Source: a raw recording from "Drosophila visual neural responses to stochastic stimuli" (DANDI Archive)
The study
The authors image motion-detection neurons in the optic lobe of living Drosophila during visual stimulation. They alter ion channel expression in single cell types to ask how the timing of excitatory and inhibitory inputs sets the speed tuning of direction-selective T4 (light edges) and T5 (dark edges) cells.

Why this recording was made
It is one of many and was not chosen for what it shows. By its label (T4T5_GC6f_TNT), it is a genetic control from a female fly: tetanus toxin transgene with no target cell type. T4 and T5 express GCaMP6f, brighter when calcium rises (two-photon, 930 nm). Left: fluorescence, fixed contrast. Right: dF/F against each pixel's 25th percentile in this clip, from -40.6% (black) to +383.4% (white), dim pixels damped. The clip covers 0 to 59.69 s in 195 frames, each averaging 4 raw frames (raw 1-780 of 12762), timed at a stated 13 Hz (the series header says 3 Hz, taken as an error). Smoothed 1 px, enlarged 2x; scale and orientation unknown. Frames appear already motion-corrected, which can leave black margins and jumps; bleaching is not corrected. Horizontal stripes or uniform flicker are probably stray stimulus light. The stimulus shown during the clip is not stored.

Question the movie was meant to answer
Does calcium in T4 and T5 neurons of this control fly change during the session, and if so where and when?

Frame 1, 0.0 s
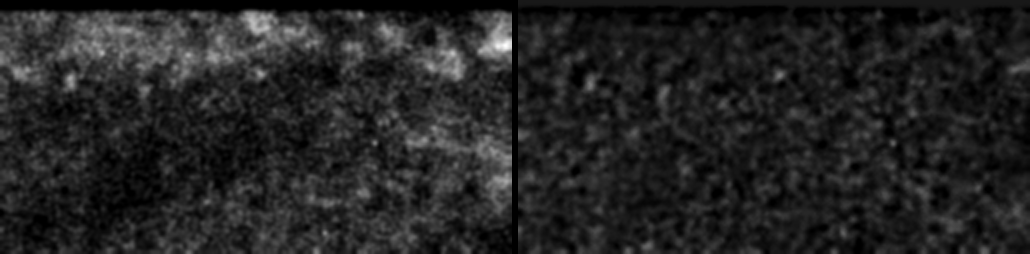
T4 and T5 neurons are the fly's first strongly direction-selective cells: T4 signals moving light edges and T5 moving dark ones. From other work, T4 dendrites in the medulla and T5 dendrites in the lobula compare excitatory and inhibitory inputs arriving from neighbouring points in visual space with different delays. Motion in a cell's preferred direction depolarizes it, opens voltage-gated calcium channels and makes GCaMP6f brighter. The axons of both types carry this signal to four lobula plate layers, one per direction. Because this control's tetanus toxin transgene has no target cell type, these circuits should transmit normally, and the recording asks where and when their calcium changes.

At the start, the neurons look close to rest. Resting GCaMP6f is strongest in a patchy band of neurites with brighter, bouton-sized spots, next to a dimmer zone and a second, weaker labelled region. The band is probably neuropil packed with T4/T5 processes, perhaps lobula plate terminals, but the frame cannot settle which. Calcium relative to baseline is low nearly everywhere; the few slightly raised specks in and beside the band could be small spontaneous signals, but the fine grain elsewhere, including the close-up, is mostly photon noise. No coordinated, layer-wide response is under way.

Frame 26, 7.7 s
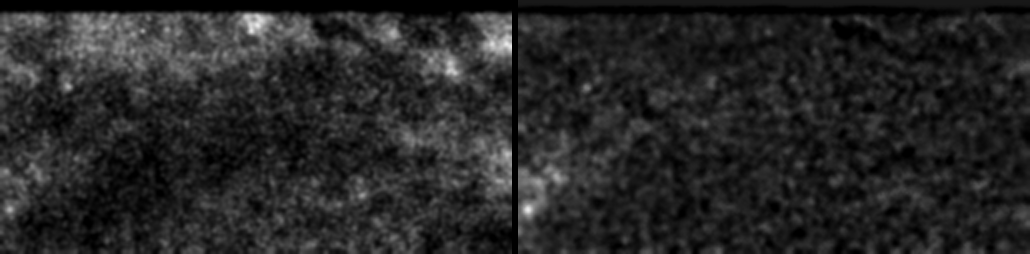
T4/T5 calcium stays near rest for most of this interval, then rises in one small area. At 7.1 s there is still nothing above noise; by 7.4 s a group of processes at the edge of the field, across the dim zone from the bright band, has nearly doubled its fluorescence, and by 7.7 s it stands at about 125% above rest. One bouton-sized spot is brightest, with a weaker patchy halo. The step within about 0.3 s fits rapid calcium entry.

These neurites were faint at rest, so low resting GCaMP6f did not mean that labelled processes were absent. Probably a few neighbouring cells depolarized and admitted calcium through voltage-gated channels. Because T4/T5 are arranged retinotopically, an edge moving through a small part of visual space could do this, but so could spontaneous activity. The bright band shows no matching rise, which argues against a field-wide response or stray light. The band's landmarks hold their places across the rise, so lateral tissue movement does not explain it.

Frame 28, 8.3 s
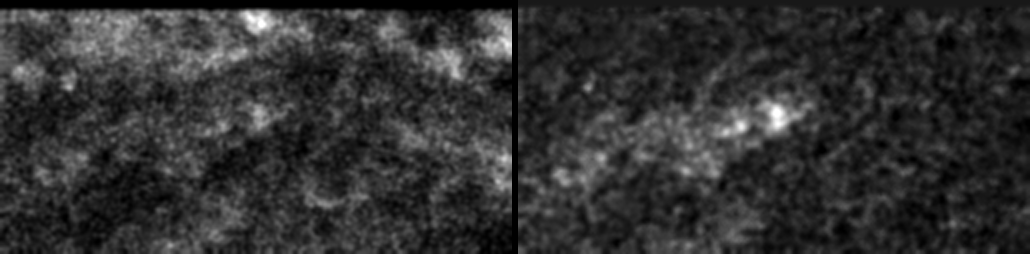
Calcium activity now recruits a whole strip of T4/T5 processes rather than one small group. By 8.0 s the rise extends from the edge site into the zone that was dim at rest, running roughly parallel to the bright band. By 8.3 s it is strongest at the far end, in two bouton-sized clusters that are also brighter in raw fluorescence, while the first spot has faded.

The early signal now looks like the start of a broader response, not an isolated local event. Sequential activation fits an edge crossing neighbouring retinotopic positions, but most of the extension came in one step of about 0.3 s, so steady travel is not established. The sharp boundary and quiet bright band suggest that one lobula plate layer, sharing a preferred direction, is active while another is not; this remains a guess without the stimulus record. The bright band's landmarks stay nearly in place, making lateral tissue shift an unlikely cause, although a change in focal depth could contribute.

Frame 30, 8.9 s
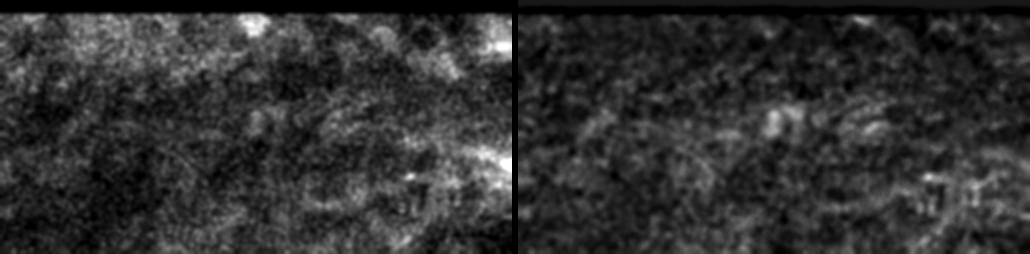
Calcium activity moves on through the T4/T5 processes, falling where it began while new groups join. By 8.6 s the field-edge end of the strip is nearly back to rest, the far bouton-sized cluster near the band is still close to its peak, and a dimmer patch farther into the dim zone, with another toward the field edge opposite the band, reaches its own maximum. By 8.9 s the far cluster has dropped by about a third. Loss this quick fits calcium entry stopping, followed by pump-driven clearance and GCaMP6f unbinding. Rise and decline in the same order strengthen the idea of activity passing along neighbouring retinotopic positions, as a moving edge would cause, though the stimulus remains unknown.

At 8.9 s a patch just beyond the far cluster has nearly doubled its fluorescence, probably the next cells in sequence, and processes in the second labelled region and toward the opposite edge brighten too. Streaks, bars and a wider black margin show that the tissue moved during this frame, which distorts their shapes, but these rises remain once the displacement is allowed for. The bright band still shows no coordinated calcium rise.

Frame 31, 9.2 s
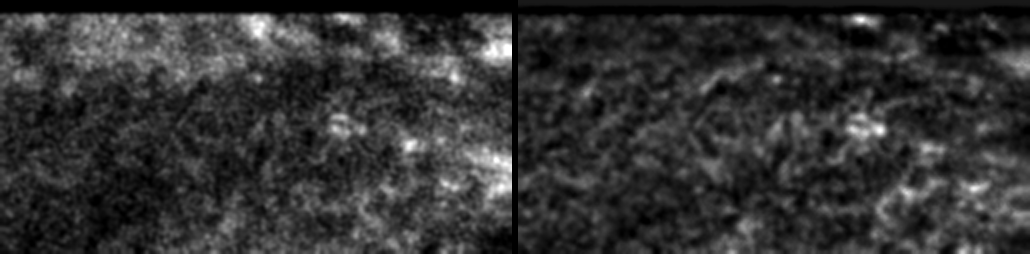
Activity has passed to the next group of T4/T5 processes along the strip. The weak, streaked patch just beyond the far cluster has become a compact group of bouton-sized spots, about 175% above rest, while the cluster before it has fallen to about 50%. Brightness rises in raw fluorescence as well as relative to baseline, so this is a genuine calcium rise.

With the first site, the far cluster and now this group peaking in turn, a moving edge crossing neighbouring retinotopic positions becomes more plausible: each group probably depolarizes as the edge reaches its receptive field, then clears its calcium. A spontaneous sequence remains possible without the stimulus record.

The activity is also reaching the second labelled region. A bouton on the neurite leading toward it and processes around it are now close to double their resting level, now with less barring, and this survives allowance for tissue displacement, so much of that signal is probably neural. In the resting-bright band, however, a bright spot beside a newly dark patch follows a displacement, and no band-wide response is visible.

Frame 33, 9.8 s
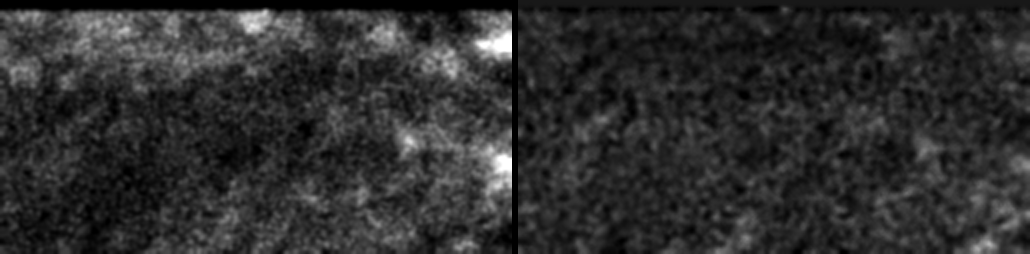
Calcium clears from most of the T4/T5 strip while the last groups, near the second labelled region and the corner beyond it, are still active. The compact group that peaked at 9.2 s is a weak haze at 9.5 s and at about half its neighbour's level by 9.8 s, as expected if depolarization stops, calcium is pumped out and GCaMP6f unbinds. The bouton on the next neurite peaks at 9.5 s, at about double its resting fluorescence, and then declines. That is probably one more step of the same sequence, as an edge crossing the retinotopic map would produce.

The second labelled region is fading from its peak but stays bright at the side edge. In the corner where the side edge meets the field edge opposite the band, a bouton-sized patch has risen steadily since 8.9 s and is more than double its resting level at 9.8 s. This is new recruitment rather than residual calcium, and it outlasts the displacement seen at 9.2–9.5 s. The bright band as a whole stays near rest, although the bouton-rich cluster at its side-edge end has brightened by about a third, so a slower, weaker signal may be present there.

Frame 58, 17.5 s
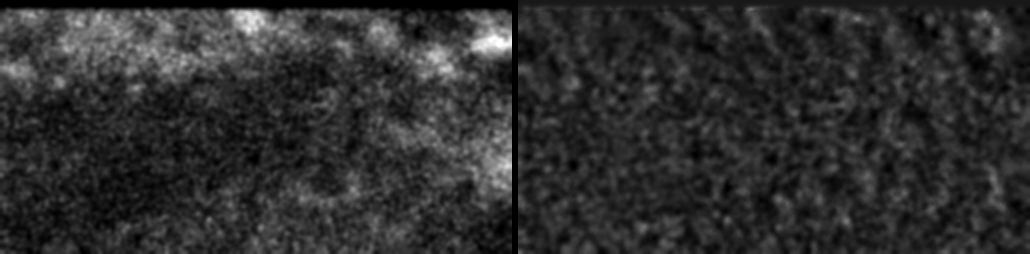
The T4/T5 processes finish one sequence and then produce a separate local rise before settling at rest. At 10.2 s a bouton-sized spot in the corner beyond the second labelled region reaches nearly three times its resting fluorescence and is largely cleared by 10.8 s. A cluster at the field edge, across the dim zone from the bright band, clears more slowly, staying mildly raised until about 11.7 s. The bouton-rich end of the band also stays raised by about 30–40% until about 11.4 s before slowly relaxing, which suggests a longer-lasting calcium load there.

At 13.5 s the field-edge cluster rises again, to more than double its resting level, together with weaker, diffuse activity in the dim zone close to the band. The dim-zone patch persists at 13.8 s, when tissue displacement has largely gone, so it is probably a real calcium rise. Both are at most weak by 14.2 s and gone by 15.1 s.

These sites were also active in the earlier sequence, so the same neurites were probably driven again, but now almost together and more weakly. A poorly matched visual stimulus could do this, as could spontaneous depolarization. Apart from its end, the bright band shows no coordinated rise, and only noise-level variation remains by 17.5 s.

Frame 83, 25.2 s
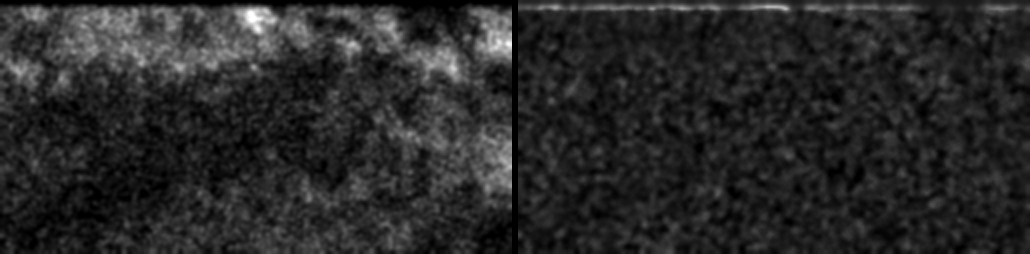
A small group of T4/T5 processes at the side edge of the field, in the second labelled region, takes up calcium and then clears it. Two neighbouring bouton-sized spots rise abruptly between 21.8 and 22.2 s, peak at about 2.5 times their resting fluorescence by 22.8 s, and have a weak halo. At 21.5 s there was only a faint streak there, barely above noise. Both spots are weaker but still visible at 24.0 s and near baseline by 24.6 s.

Calcium is thus held for about 2 s, longer than the half-second declines seen near 8.9 s, perhaps because the depolarization was longer or repeated, or because more calcium had to be pumped out. The spots rise and fall together with no spread to their neighbours, so a few cells with nearby receptive fields, or branches of one cell, are probably responsible. A faint, diffuse haze in the dim zone at 22.5 and 23.4 s is barely above noise and could be weak accompanying activity. Local visual input and spontaneous activity both remain possible. The bright band stays at rest; the line along its outer edge at 25.2 s follows the shifting correction margin and is not a calcium response.

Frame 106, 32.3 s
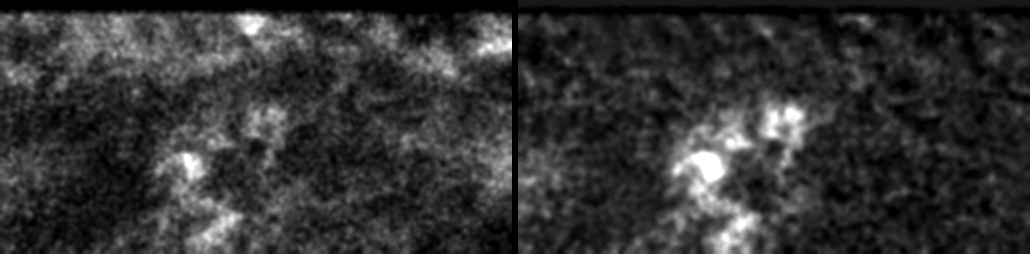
T4/T5 processes in the zone that was dim at rest now take up calcium in a clear order, after about six seconds near baseline. At 31.7 s there is only noise; by 32.0 s a cluster close to the bright band is already more than three times its resting brightness, while the rest of the future arc is only starting. By 32.3 s several bouton-sized clusters form a connected arc from there to the opposite field edge. The brightest exceeds the top of the relative scale, helped by its low resting fluorescence, but raw fluorescence clearly rises too.

Neighbouring cells or their terminals have therefore depolarized one after another within about 0.6 s, beginning near the band and extending toward the opposite field edge. A local edge moving in their preferred direction could cause this; spontaneous activity is also possible. Processes inside the arc stay dim, so recruitment is patchy. A weak, diffuse rise at the side edge farthest from the second labelled region, also present from 32.0 s, is a second site.

The correction margin has widened, but the response begins before the tissue moves, so displacement does not create it. The bright band again shows no coordinated response.

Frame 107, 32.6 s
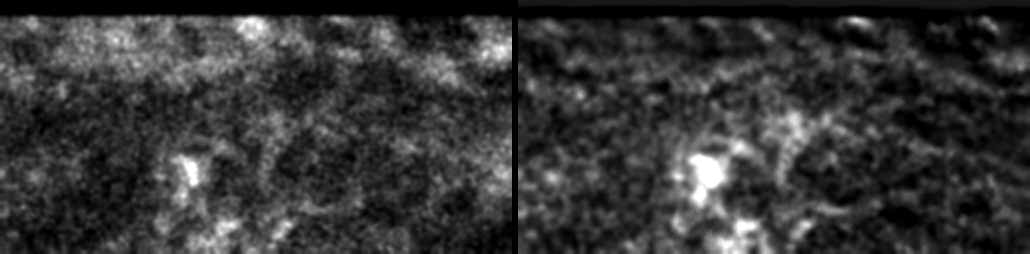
The T4/T5 arc is already splitting into processes that lose calcium and processes that hold it. The cluster nearest the bright band, the first to rise, has lost about half its signal since 32.3 s. The brightest cluster stays above the top of the scale and now extends slightly toward the field edge, where a further small spot and a thin neurite leading from it have become visible. A patch farther along the dim zone, toward the second labelled region, is also beginning to rise.

Neighbouring cells therefore seem to be depolarized at different times, with calcium entry ending first near the band while it continues at the brightest site and begins farther on. Because the near-band cluster also rose first, unequal calcium loads alone do not explain this uneven decay; a local edge passing across the retinotopic map would explain both the rise and the fall.

The tissue is more displaced here than at any earlier moment, and the small bright spots paired with dark patches in the band reflect that, so the band still shows no convincing response. The difference between the clusters remains once the displacement is allowed for.

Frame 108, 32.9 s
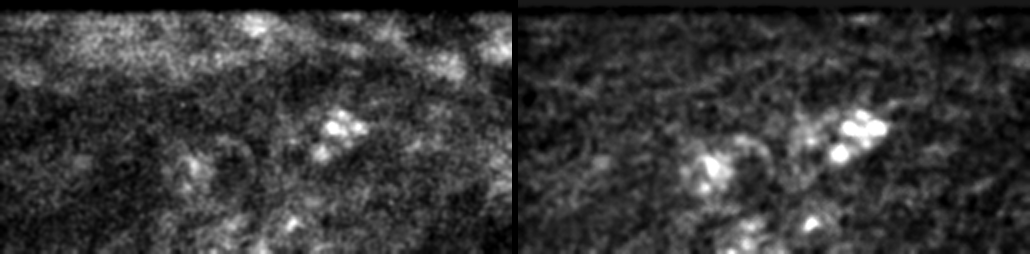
Calcium activity moves on to a new group of T4/T5 processes just beyond the fading strand, along the dim zone and toward the second labelled region. About five bouton-sized spots, only faintly raised at 32.6 s, now reach more than four times their resting fluorescence and the top of the relative scale. A rise this large within about 0.3 s fits rapid calcium entry through voltage-gated channels. The strand persists beside them as a haze, so it has not simply shifted into their place.

The earlier brightest cluster has dimmed by about a third but remains strongly raised, while one small spot near the field edge reaches its peak. Activity is thus advancing along a broad front, both along the strip and near the opposite field edge, rather than in a single line. The same compact site followed the near-band cluster at 8–9 s, so the order of recruitment is repeating. An edge crossing neighbouring receptive fields could drive both sequences, though spontaneous activity remains possible.

The band's bright-dark pairs have cleared as the margin narrows, supporting displacement there; refocusing may have sharpened the new spots. The band remains near rest.

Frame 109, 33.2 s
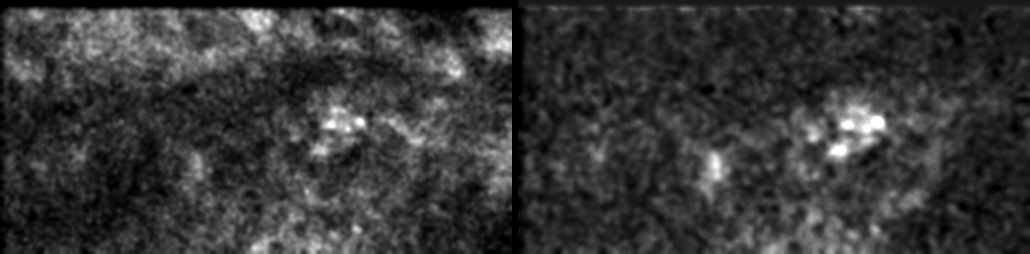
Calcium clears from the older T4/T5 sites while activity advances along the field edge opposite the bright band. The cluster that was brightest at 32.3 s has shrunk to one elongated spot, and the thin curved neurite beside it has sunk into the noise. The small spot near the field edge is also fading. The compact group that rose at 32.9 s is still strongly active, but it is dimmer in both raw fluorescence and relative signal.

Farther along the field edge, toward the second labelled region, a broad patch of processes has roughly doubled its resting fluorescence, where it was only weakly raised at 32.9 s. These cells are probably being recruited next, so the active front is moving, not merely collapsing. The neurite beyond the compact group is also rising, by about half its resting level, although resting GCaMP6f contributes much of its raw brightness.

Older sites falling as processes ahead of them rise fits activation in turn, as in the sequence at 8–9 s and as a moving edge would cause. The band's landmarks are back in place, so this is not a sideways shift of already bright processes. The bright band remains near rest.

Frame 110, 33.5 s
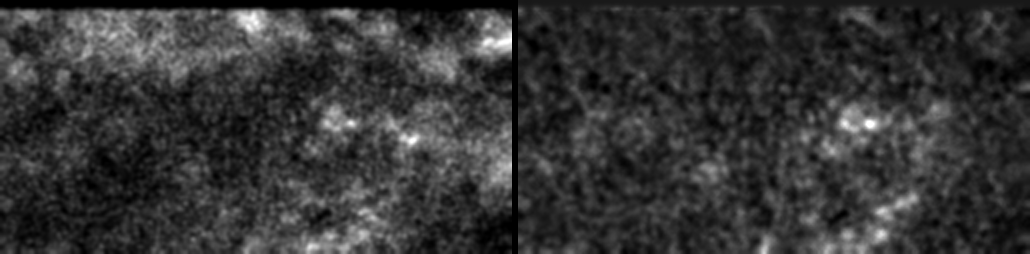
Calcium moves on to the neurite beyond the compact group and to processes at the field edge opposite the bright band, as the T4/T5 sites behind them clear. Of the compact group's strongly raised bouton-sized spots, one still stands out with a weaker neighbour; the rest are haze, and raw fluorescence has dropped with them. The elongated remnant of the cluster that was brightest at 32.3 s is far below its peak. Later recruitment followed by later decay fits activation in turn along the strip, as does the rapid loss when calcium entry stops and pumps take over.

The next steps are under way. A bouton on the neurite has nearly doubled its resting fluorescence; its relative rise looks small on the fixed grid because the tissue is slightly displaced sideways and the neurite is bright at rest. At the field edge, a streaked group has climbed further, to about two and a half times rest. A dark streak nearby shows that displacement distorts its outline, but the increase remains once that is allowed for. An edge reaching these receptive fields would explain the order. The band stays near rest.

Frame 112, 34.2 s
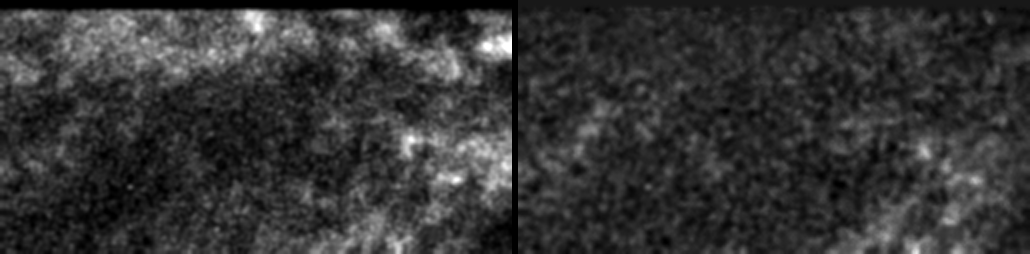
T4/T5 activity reaches the far part of the strip and the field edge opposite the bright band, then begins to decline. By 33.8 s the group that was clearing has become a weak haze, while the bouton-sized spot on the neurite just beyond it peaks at nearly two and a half times its resting fluorescence. By 34.2 s that spot has dimmed, and small patches farther along, in the labelled region at the side edge, have about doubled. Calcium probably entered successive neighbouring terminals, as an edge crossing the retinotopic map would cause. Spontaneous activity remains possible.

The processes at the field edge peak at 33.8 s, near three times their resting level with one especially strong spot, before softening to a diffuse haze whose brightest part lies farther along the edge. The band's landmarks hold their places in both frames, so tissue movement does not explain these rises. Most of the bright band stays near rest, so recruitment remains regional.

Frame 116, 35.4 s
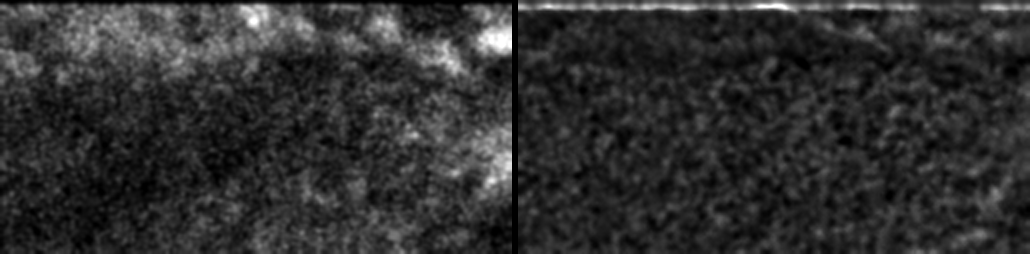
The T4/T5 processes clear the last of this calcium episode and return close to rest, in roughly the order they were recruited. The spot on the neurite is down to about a third above rest by 34.5 s and a trace by 34.8 s, while patches farther along, toward the side-edge region, stay raised and fade mostly between 34.5 and 35.1 s. The haze at the field edge opposite the bright band goes over the same period, as does a weak patch at the far side of the dim zone. Raw fluorescence falls with them, as expected if calcium entry has stopped and pumps are restoring resting levels.

The bouton-rich cluster at the side-edge end of the bright band behaves differently. It brightens by about 40% at 34.5 s and decays only slowly, as it did after the sequence at 8–10 s, so it is probably a late, longer-lasting calcium rise. The rest of the band shows no convincing response; the bright line along its outer edge follows the narrowing correction margin.

The sequence probably ends here, perhaps because an edge left these receptive fields. A few small patches near the side edge stay mildly raised through 35.4 s, possibly as residual calcium.

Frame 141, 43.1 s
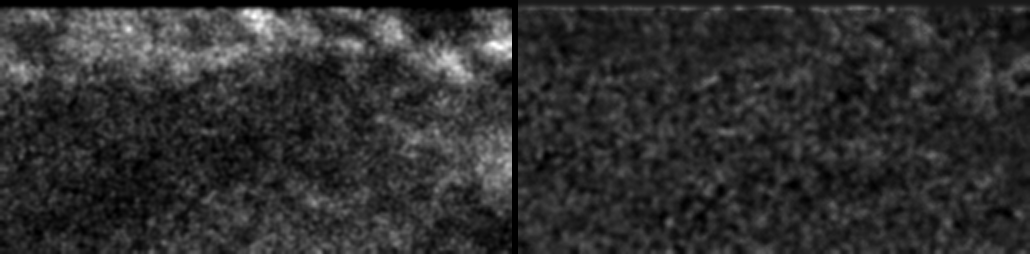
T4/T5 processes stay close to resting calcium for most of this interval, so the sequence that ended near 35 s is not renewed. A short after-rise comes first: at 35.7 s the side-edge patch and a spot at the field edge opposite the bright band brighten briefly, by about 70%, and both are much weaker by 36.0 s and at baseline by 36.6 s. Their processes stay visible in raw fluorescence because they are rich in resting GCaMP6f.

A few weak, bouton-sized rises are the only other candidate events. At 39.1 s the field-edge cluster that was active at 13.5 s rises again, and at 39.4 s another spot farther along the same edge; at 40.6 s a spot in the side-edge region follows. Each brightens in raw fluorescence too, but lasts a second or less, and none builds into a strip-wide response. Single terminals, or a few in turn, may have depolarized briefly, spontaneously or with weak local input. The faint streaks near the side edge at 43.1 s probably reflect slight movement. The bright band remains at rest, so its strong fluorescence still reports indicator content rather than activity.

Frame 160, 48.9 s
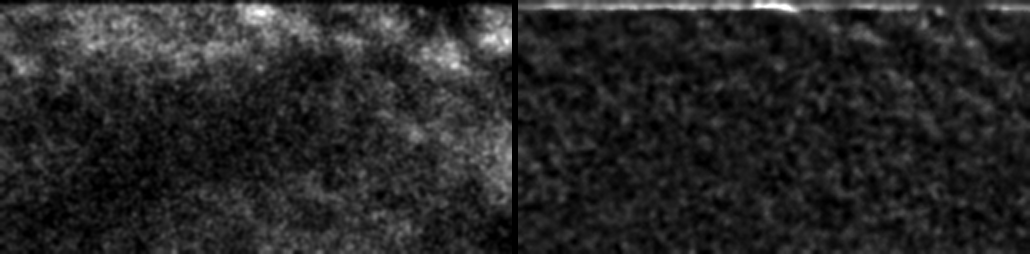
The T4/T5 neurons stay near resting calcium through almost all of this interval. No group of processes rises above noise along the strip that was active near 8 and 33 s or at the field edge opposite the bright band. The one candidate event is in the side-edge region: at 46.8 s the bouton-sized spot that was strongly active near 22–24 s brightens again in both raw fluorescence and relative signal, by about 70%, and fades within a second. It is much weaker than before and recruits no neighbours, so a single terminal may have been driven briefly. The bright line along the band's outer edge comes and goes with the correction margin, and the faint streaks beside it follow small displacements, so neither is a calcium response.

Coordinated activity has thus been absent for over 13 s since the last sequence. The cells were probably receiving little preferred-direction motion within their receptive fields. Silence is expected of direction-selective cells without such input and does not suggest impaired neurons, although an unsuitable stimulus would look the same. Resting fluorescence in the band is also largely preserved, with no obvious bleaching or loss of focus to hide a strong response.

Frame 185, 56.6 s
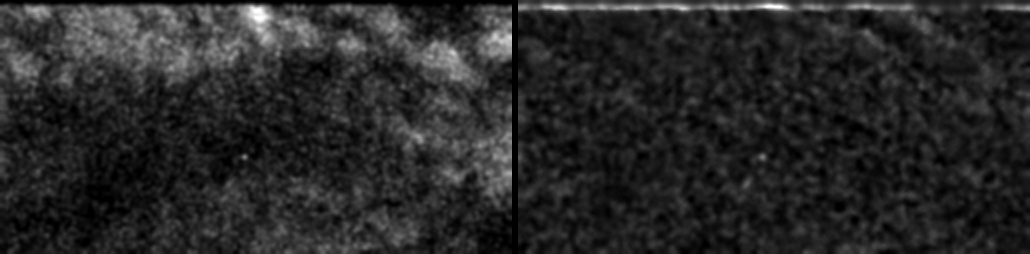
The T4/T5 neurons stay at resting calcium, so the lack of a coordinated response that followed the sequence near 34 s has now lasted about 21 s, broken only by a few weak candidate rises. Neither the strip that was active near 8 and 33 s nor the opposite field edge shows a group rising above noise.

The faint streaks at 52.9 s, in the band and the side-edge region, come with dark partners and a sudden narrowing of the correction margin, so they probably reflect brief tissue movement. Afterward the bright cluster between the band and the side-edge region looks more elongated, with only a slight relative rise along it; a small sideways shift exposing more of its resting GCaMP6f explains this better than calcium entry. The pinpoint specks at 55.4 and 56.6 s are smaller than the boutons seen active earlier and appear once each, as detector noise would.

Resting fluorescence is preserved, so lost indicator does not explain the silence. The cells probably lack effective motion input, though the stimulus is unknown.

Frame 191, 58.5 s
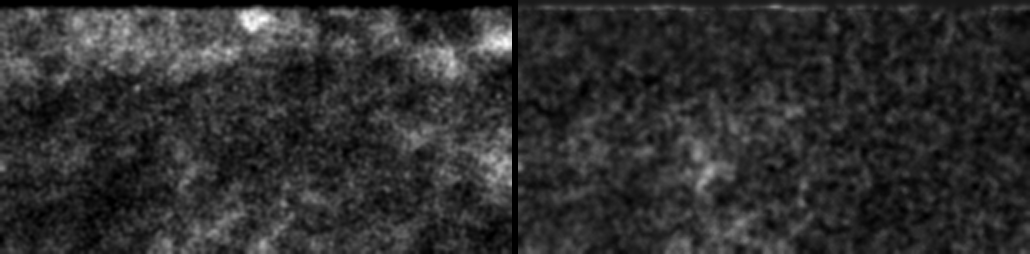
T4/T5 processes in the dim zone begin to take up calcium again, ending about 22 s without a coordinated response. A weak patch appears first at the side edge farthest from the second labelled region, by 57.2–57.5 s, and becomes a faint haze at 57.8 s. By 58.2 s a second, stronger patch rises farther into the dim zone. By 58.5 s the side-edge patch has softened, while the inner one has sharpened into a short, bent, neurite-like strand, with weaker signal around it and toward the field edge opposite the band.

Inward recruitment over about a second fits neighbouring cells depolarizing in turn, as a moving edge could cause, but the rise is far weaker than at 32 s, perhaps because it is just starting or poorly driven. Spontaneous activity remains possible.

Raw fluorescence rises only modestly, and streaking at 57.2 s followed by a wider margin means a focal shift could contribute. The bright band stays at rest, so recruitment is again regional.

